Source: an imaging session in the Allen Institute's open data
# Running lifts VIP cells, pictures hold them down, and the balance shifts with depth

About an hour into this recording, a mouse had been running for more than two minutes with its pupil wide open. These are the textbook conditions for activating the VIP interneurons of visual cortex, yet most of its VIP cells were close to their resting level. Then the pictures it had been watching stopped and the screen stayed grey. The mouse ran on, and within ten seconds the cells' fluorescence rose by about three-quarters.

That moment shows the two forces that governed these cells all session. Running pushed them up, and patterned images held them down. The contest came out differently at different depths: deep VIP cells followed running whatever was on the screen, while many near the surface did little until the screen went blank. Time mattered too. The cells' well-known response to a missing picture was absent at the start and took some twenty minutes to develop.

## The circuit and the experiment

VIP cells, named for the vasoactive intestinal peptide they make, are inhibitory neurons concentrated in the upper cortical layers. Other work has shown that they inhibit somatostatin interneurons, which in turn inhibit pyramidal cells. Active VIP cells can therefore make the cortex more responsive. Running activates them, in part through acetylcholine from the basal forebrain (Fu et al., 2014). Somatostatin cells inhibit them in return, and high-contrast patterns tend to suppress them (Millman et al., 2020).

Here, two-photon imaging of the calcium indicator GCaMP6f followed 116 VIP cells at once in a seven-month-old male mouse. Fifty lay in primary visual cortex (V1) and 66 in the neighbouring lateromedial area (LM), with one field of view per depth in each area. They fell into three tiers: 43 shallow cells at 73–87 µm below the surface, 46 middle cells at 158–166 µm and 27 deep cells at 213–282 µm. "Deep" is relative, since all were in the upper layers.

The mouse had been trained to report changes among eight natural pictures and had seen them in 56 earlier sessions. This was its first passive session with them, with no rewards to earn. For an hour, a picture appeared for a quarter of a second, followed by half a second of grey. Each picture repeated several times before another replaced it, and 169 scheduled showings were omitted. Five minutes of grey came before and after, and a short film looped at the end. The mouse mostly sat still, but ran in 18 distinct bouts that filled 19% of the picture hour.

Activity below means the percentage by which a cell's fluorescence exceeded its usual level when the mouse sat still watching pictures. Differences are in percentage points, and values are means across cells unless stated. All measurements come from this one session. The mechanisms offered are interpretations, because only VIP cells were recorded.

## 1. Pictures hold the cells down, whether the mouse runs or rests

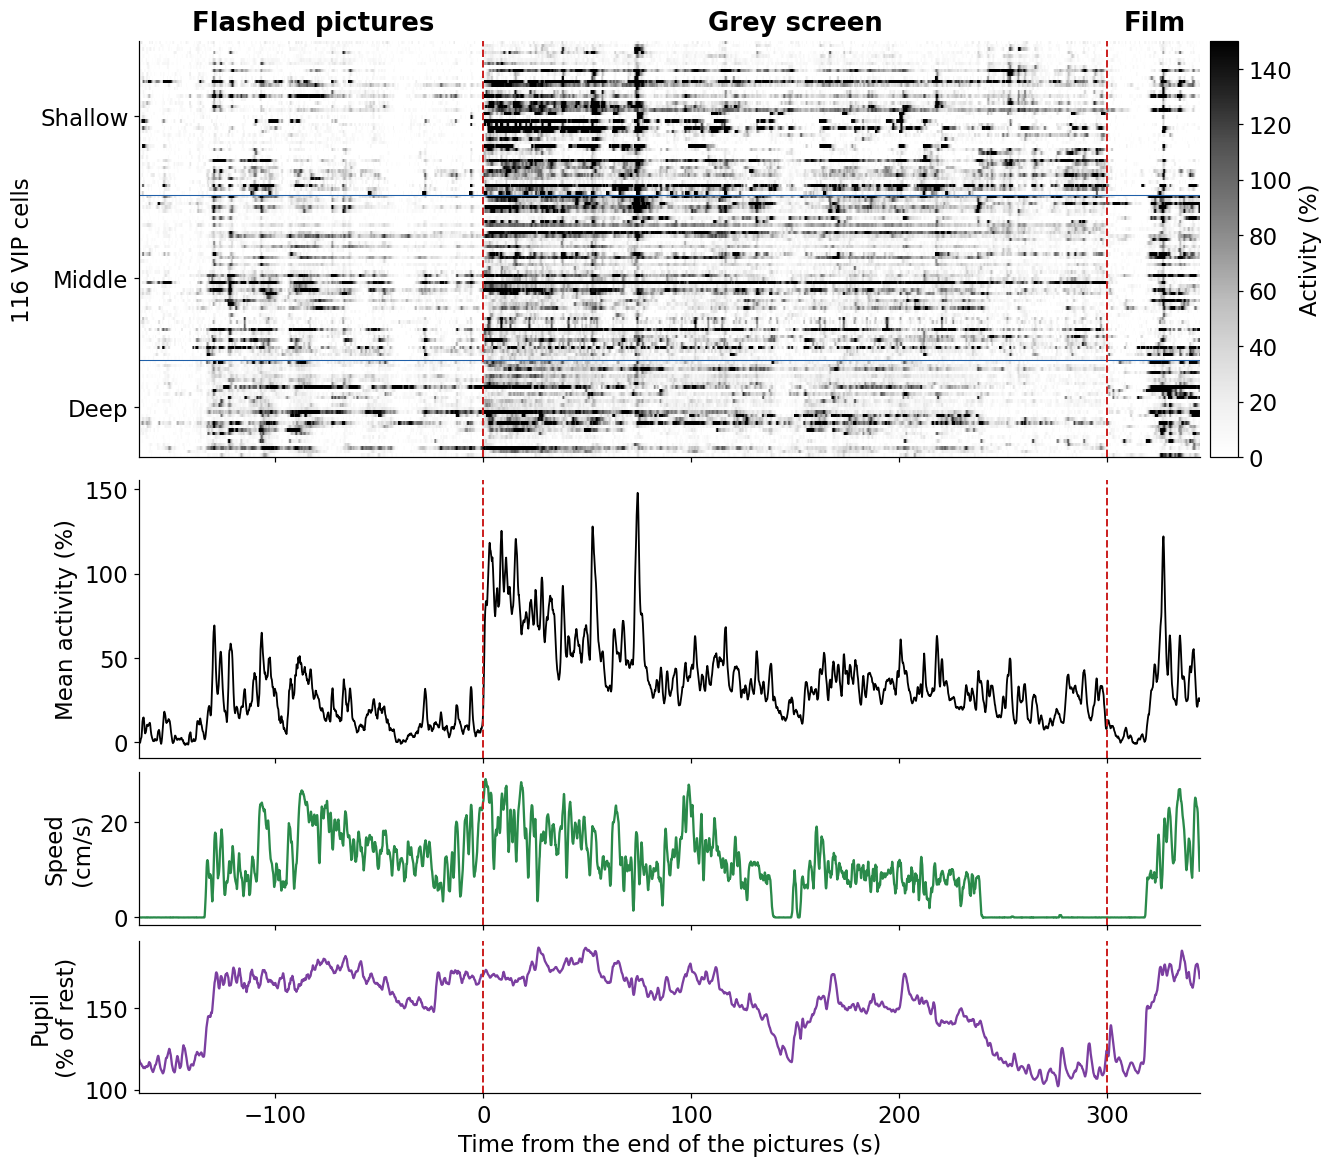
The figure shows the long run that happened to span the end of the pictures. Mean activity was 10% in the last ten seconds of pictures and 93% in the first ten seconds of grey. Pupil diameter changed by only 1%. Comparing the minute before with the minute after, virtually every cell rose, 101 of them by more than ten points.

The mouse did speed up, from 18 to 22 cm/s, and activity had been sagging during the run before the pictures ended. Both exaggerate the jump. But at moments of this run matched for speed and pupil size, the cells still averaged 24% with pictures and 64% without. The surge faded over the next minute or two, to about 43%, so part of it may be a passing reaction to the abrupt change. An unexplained surge just as large opened the recording, with the mouse still and the screen grey, and died away in half a minute.

The pictures ended only once, but the two opposite transitions, both with the mouse still, agreed. Activity fell from 17% to 1% when the pictures first began, and from 23% to 3% when the film began. Suppression therefore needed neither flashing nor the trained pictures. A blank screen in front of a still mouse sustained about as much VIP activity (18–23% in the two grey periods, leaving out the opening surge) as running did in front of pictures (23%). Pictures did not cancel the effect of running, which added about 22 points during them and between 10 and 47 in the three runs on grey.

The same tug appeared in miniature at every showing. In the still mouse, 95 cells crept upward during the grey gap, by about one point on average. The population turned downward within a tenth of a second of the next picture. Pooled over pictures, 79 cells fell reliably after picture onset and only three rose.

The probable mechanism is that large, contrast-rich images recruit somatostatin cells, which inhibit VIP cells. Half a second of grey seems too short for that inhibition to wear off, so a picture present only a third of the time keeps the population down almost continuously.

## 2. Deep cells follow running through the pictures, and many shallow cells do not

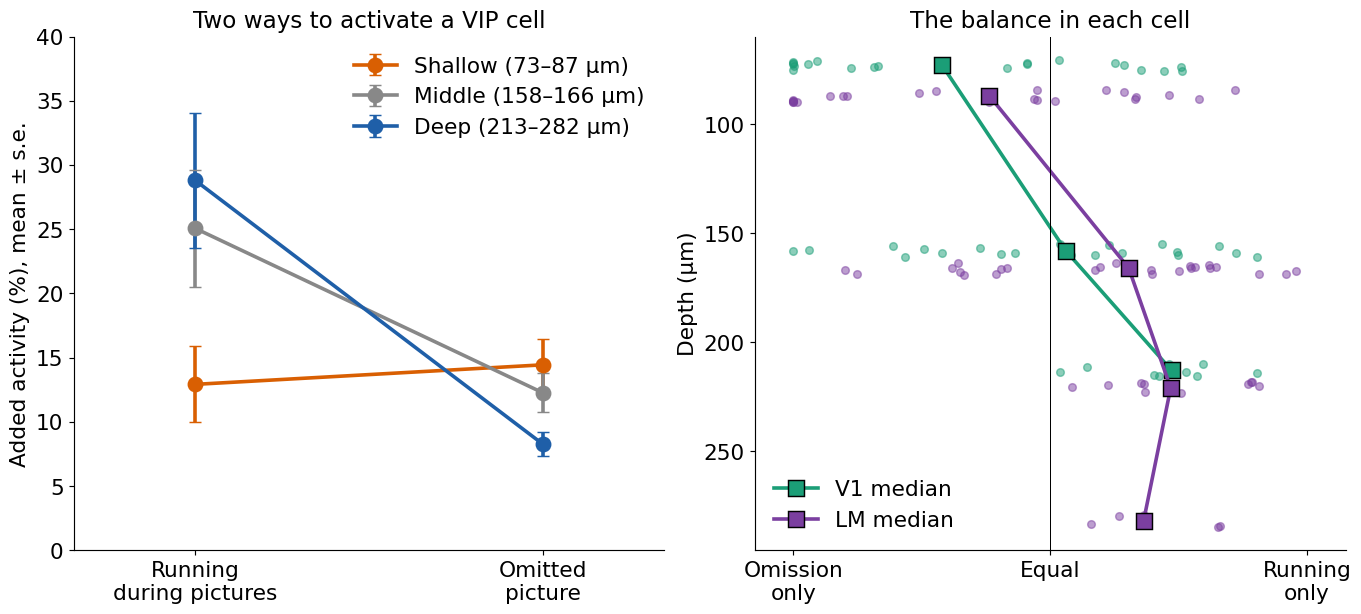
During the pictures, running reliably activated all 27 deep cells, 40 of the 46 middle cells and only 25 of the 43 shallow cells. It added 29 points to the deep tier, 25 to the middle and 13 to the shallow, and deep outdid shallow in all 18 runs. The typical cell changed less than these means suggest (medians of 16, 14 and 6), because twelve cells supplied 42% of the total increase.

Shallow cells were not simply unresponsive. An omitted picture raised them by 14 points, against 8 for deep cells, although that excess came from LM alone and there was no overall depth trend. What changed clearly with depth was the balance. The sustained rise with running outweighed the brief rise after an omission in every deep cell, but in only 15 of the 43 shallow cells. The gradient appeared separately in V1 and LM, with rank correlations between depth and balance of 0.48 and 0.51. Each cell's balance was stable across independent halves of the runs and omissions (correlation 0.90).

Three runs during the film offered a separate test and gave the same answer: running added 24 points to deep cells and 4 to shallow ones. The gradient also held among the clearest cell bodies, and after fully discounting the glow of surrounding nerve fibres.

The three runs on a grey screen disagreed with one another. In the opening grey period, shallow cells gained 62 points against 41 for deep cells. In the run that outlasted the pictures, both tiers stood about 34 points above their resting level on grey, but that includes the surge. In the last run, after the surge had faded, the gradient was back: deep cells gained 21 points and shallow cells only 1, staying just above 30% whether the mouse ran or sat. So the shallow tier can respond strongly to running, but removing the images does not guarantee that it will.

Only two cells, both in shallow V1, reliably dimmed with running, by 2–4 points, which a slight shift of focus could explain.

Inhibitory subtypes in V1 are known to differ in how they follow behavioural state (Bugeon et al., 2022), and the gradient may reflect a changing mix of VIP subtypes. One guess is that shallow cells receive stronger visually driven inhibition. The evidence for that is mixed: in the still mouse, grey favoured shallow over deep cells at the end of the session (30% against 9%), but not reliably at the start.

## 3. A missing picture raises activity, three times more strongly during running

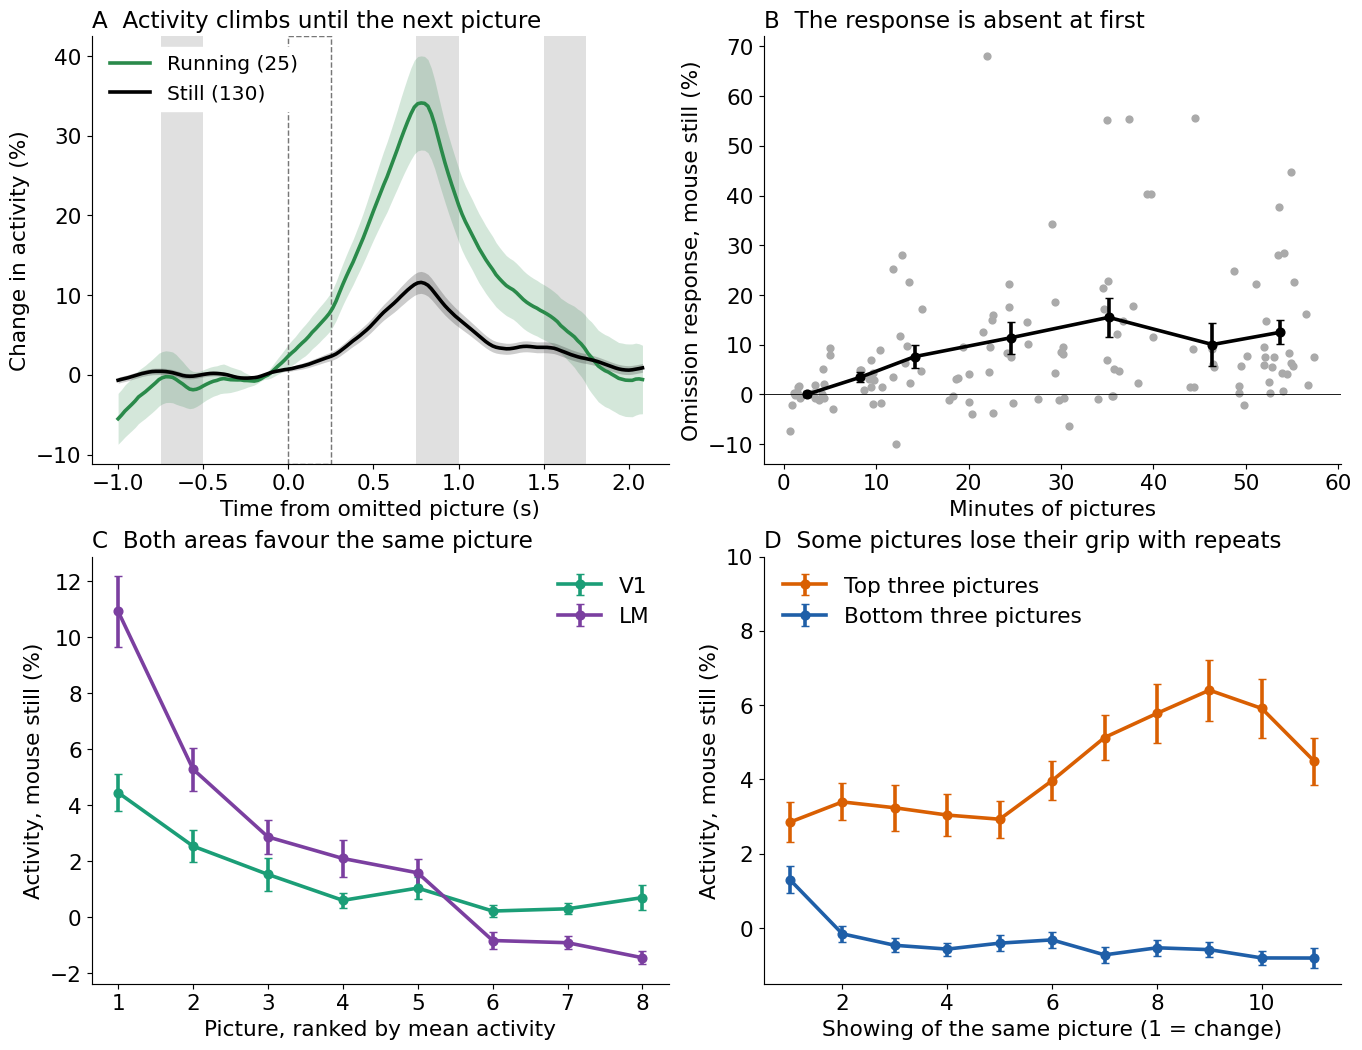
VIP cells are known to ramp up when a familiar picture is omitted from this task (Garrett et al., 2020). They did so here with no task to perform (panel A, where grey bars mark pictures and the dashed box marks the omission). Of the 116 cells, 113 rose reliably and none fell. Activity climbed until the next picture arrived, then lost half its gain in about a third of a second.

The response, measured as the extra rise by the end of the lengthened gap, was 9 points when the mouse was still and 29 when it was running. Running enlarged it in 99 cells. LM responded more than V1 (15 against 9 points overall), chiefly in the shallow tier (21 against 9) and not at all in the deep one. The two areas also fluctuated together: in the still mouse, the sizes of their responses to individual omissions had a correlation of 0.71. Neither brain movement nor speed changed reliably during the ramp, though a running mouse sped up by about 2 cm/s just afterwards.

The cells made no jump at the moment the picture was due. They were already rising at about 5 points per second. The rate grew to 9 in the first quarter second of the omission, then to 21 and 24 in the next two. Electrical recordings in this task likewise found that visual cortical firing ramps straight through an omission (Nitzan and Buzsáki, 2025).

Release from inhibition is the simplest account. A longer gap would uncover whatever excitation the cell is receiving, and running would supply more of it. In keeping with this, cells with large omission responses tended to surge most when the pictures ended for good (correlation 0.62). A true expectation signal is not excluded, because the rhythm never varied and the ramp did steepen after the due time. The indicator's nonlinearity may also inflate the threefold gain.

## 4. The omission response had to build up

This mouse had met omissions in eight earlier sessions, yet its VIP cells at first ignored them (panel B). With the mouse still, the 17 omissions of the first five minutes produced a response of 0.0 ± 0.6 points (mean and standard error). The response averaged 1.5 points over the first ten minutes and 7.6 over the next ten. After twenty minutes it levelled off at 12.6 ± 1.7. It was larger in the last half hour than in the first ten minutes in 108 of the 116 cells.

The cells had been active on the grey screen just beforehand, and their small ramp between pictures was already present in the first five minutes. Their response to running did not grow over the hour. Nor did the particular pictures shown early account for the deficit.

Arousal is the serious rival, because the resting pupil widened steadily and the mouse ran more as the hour went on. However, the response grew fivefold between the first and second ten minutes, while pupil diameter differed by less than 1%. Elapsed time still predicted the response weakly once pupil size was allowed for (correlation 0.20), whereas pupil size added nothing to elapsed time. The two were so closely linked that this favours time without settling the matter.

One guess is that picture-driven inhibition initially outlasts even the lengthened gap, and shortens after hundreds of showings. Another is that the circuit must pick up the rhythm afresh in an unfamiliar, unrewarded setting.

## 5. The cells largely agree on which picture they favour

In the still mouse, 94 cells had activity that depended on which picture was repeating, but they did not divide the pictures among themselves. Sixty-six of the 94 were most active with the same one. Across all 116 cells, 70 favoured it, against about 36 sharing a favourite when picture labels were shuffled.

LM averaged 11% during that picture and about −1% during the three least favoured (panel C). V1 spanned a narrower range, from about 4% to near zero. The two areas' profiles across the eight pictures were almost identical in shape (correlation 0.97), and the overall profile held from the first half of the hour to the second (0.95). A similar order appeared during running, though too noisily to stand alone. The pupil was no wider during the favoured picture, and the differences persisted through the grey gaps. Neither arousal nor stray screen light is a likely cause.

A shared ranking is what one would expect if VIP cells pool input from many neighbours. Their level would then reflect how strongly a picture drives the local network, with the favoured picture perhaps offering the least contrast in the relevant part of the visual field. That remains a guess, since the pictures themselves were unavailable.

Weaker inhibition is probably not the whole explanation. The favoured picture also evoked a distinct rise, peaking about 0.3 seconds after onset, in about a dozen of the 66 LM cells and none of the V1 cells. No other picture did so in more than four cells. Some LM cells thus appear to be excited by it, or by its disappearance.

## 6. Activity builds as favoured pictures repeat, and a change resets it

A change of picture was the event that this mouse had been trained to report. With nothing to earn, it lowered VIP activity on average. Across 200 changes in the still mouse, activity fell from 2.8% just before the change to 1.4% over the three showings that followed it. Twenty-five cells fell reliably and none rose. In comparable stretches without a change, activity rose by half a point.

The direction, however, depended on the pictures. Leaving one of the three most favoured lowered activity by 5 points, while leaving the others made no reliable difference overall. Switching to the favourite raised it by about 5 points, with a rise in 22 of 25 such changes. The average fall is therefore mostly the loss of activity that had built up under favoured pictures.

That build-up took several seconds (panel D). For the three most favoured pictures, activity grew from 3.0% on the second to fourth showings to 5.6% on the seventh to twelfth, even in sequences with no preceding omission. The three least favoured pictures kept the cells at the floor however often they repeated.

VIP cells in V1 are known to increase their response during sustained stimulation (Heintz et al., 2022). A plausible cause here is adaptation in the pyramidal cells that drive the inhibition. As a picture repeats, those cells would respond less and the VIP cells would escape, until a new picture recruits fresh pyramidal cells. These effects are small beside that of running.

## 7. The cells lag the start of a run and begin to fade before its end

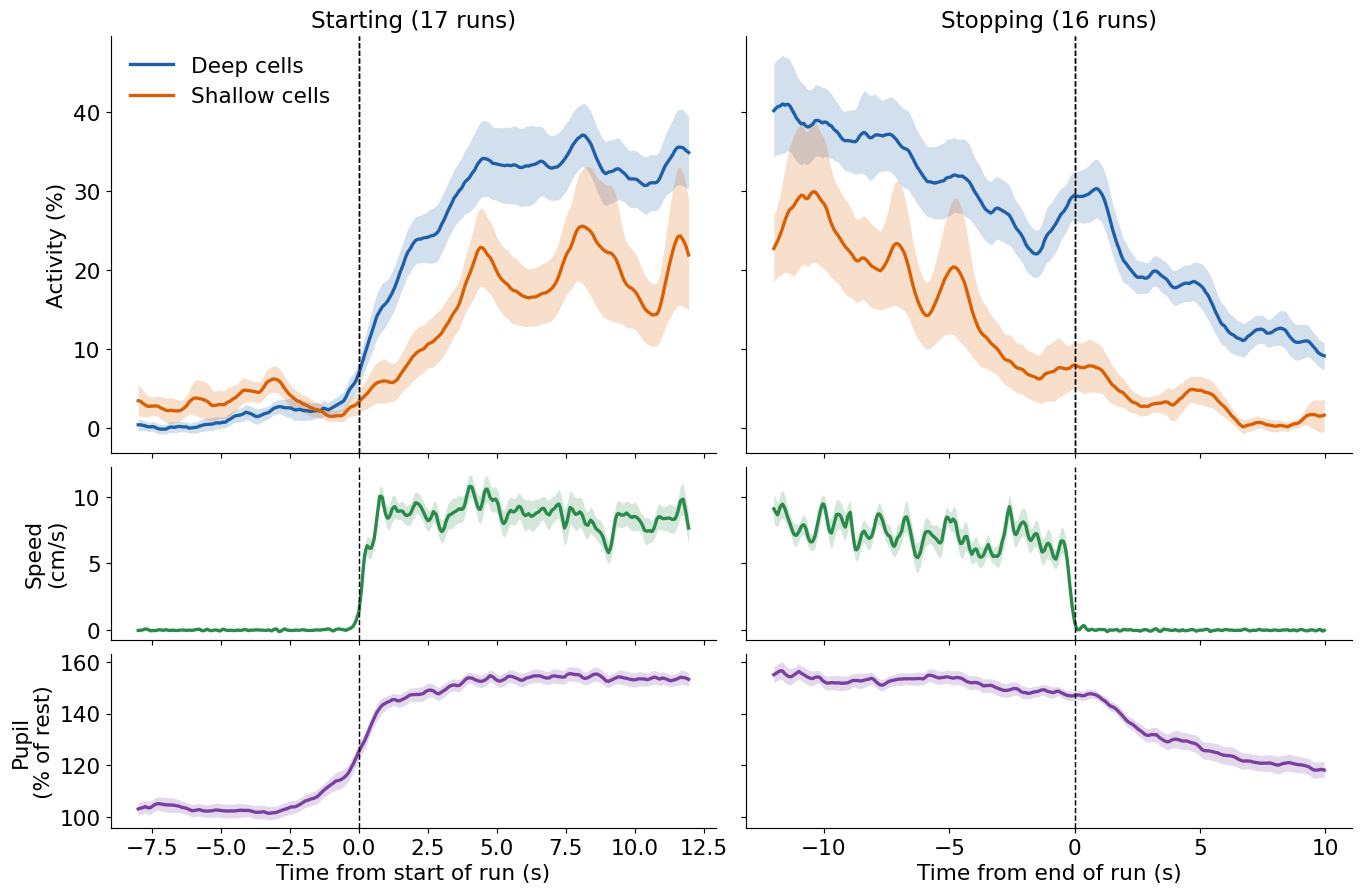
The pupil gave the clearest warning of a run, beginning to widen about 1.5 seconds before the wheel moved. The VIP population as a whole gave none. Deep cells showed a marginal early rise of 2 points, seen in 13 of 17 starts, and shallow cells showed no rise. Speed reached half its plateau within a third of a second. Deep cells took about 1.2 seconds and shallow cells about 2.8, though that difference between tiers is uncertain.

Stopping was foreshadowed more strongly. Mean activity fell from 27% at six to twelve seconds before a stop to 14% in the last three seconds, declining in 12 of 16 runs. Over the same interval speed slipped only from 7.5 to 6.9 cm/s, and the pupil narrowed by 3%. Runs of the same age that carried on showed no such fall, so time spent running does not explain it. Shallow cells faded furthest, while deep cells were still near 29% at the stop and 11% six to ten seconds later. Within a run, activity followed speed only modestly (correlation about 0.3).

These cells therefore report the movement itself only loosely. They more probably follow a slow modulatory drive, perhaps cholinergic, that builds over the first seconds of a run and starts to ebb before the animal halts.

## What this suggests about the circuit

In this mouse, VIP activity depended jointly on the animal's state and on what was on the screen. Sustained activity was highest when a running animal faced a blank screen, and lowest when a resting animal faced images. This fits the proposal that VIP cells raise cortical sensitivity when input is weak and withdraw when it is strong (Millman et al., 2020).

The session adds that this rule is not uniform. Deep cells kept signalling the running state during rich visual input, whereas many shallow cells barely did, and the response to a missing picture grew over tens of minutes. If other animals show the same pattern, the disinhibition that reaches pyramidal cells during running comes from a different mix of VIP cells depending on what the animal is looking at.

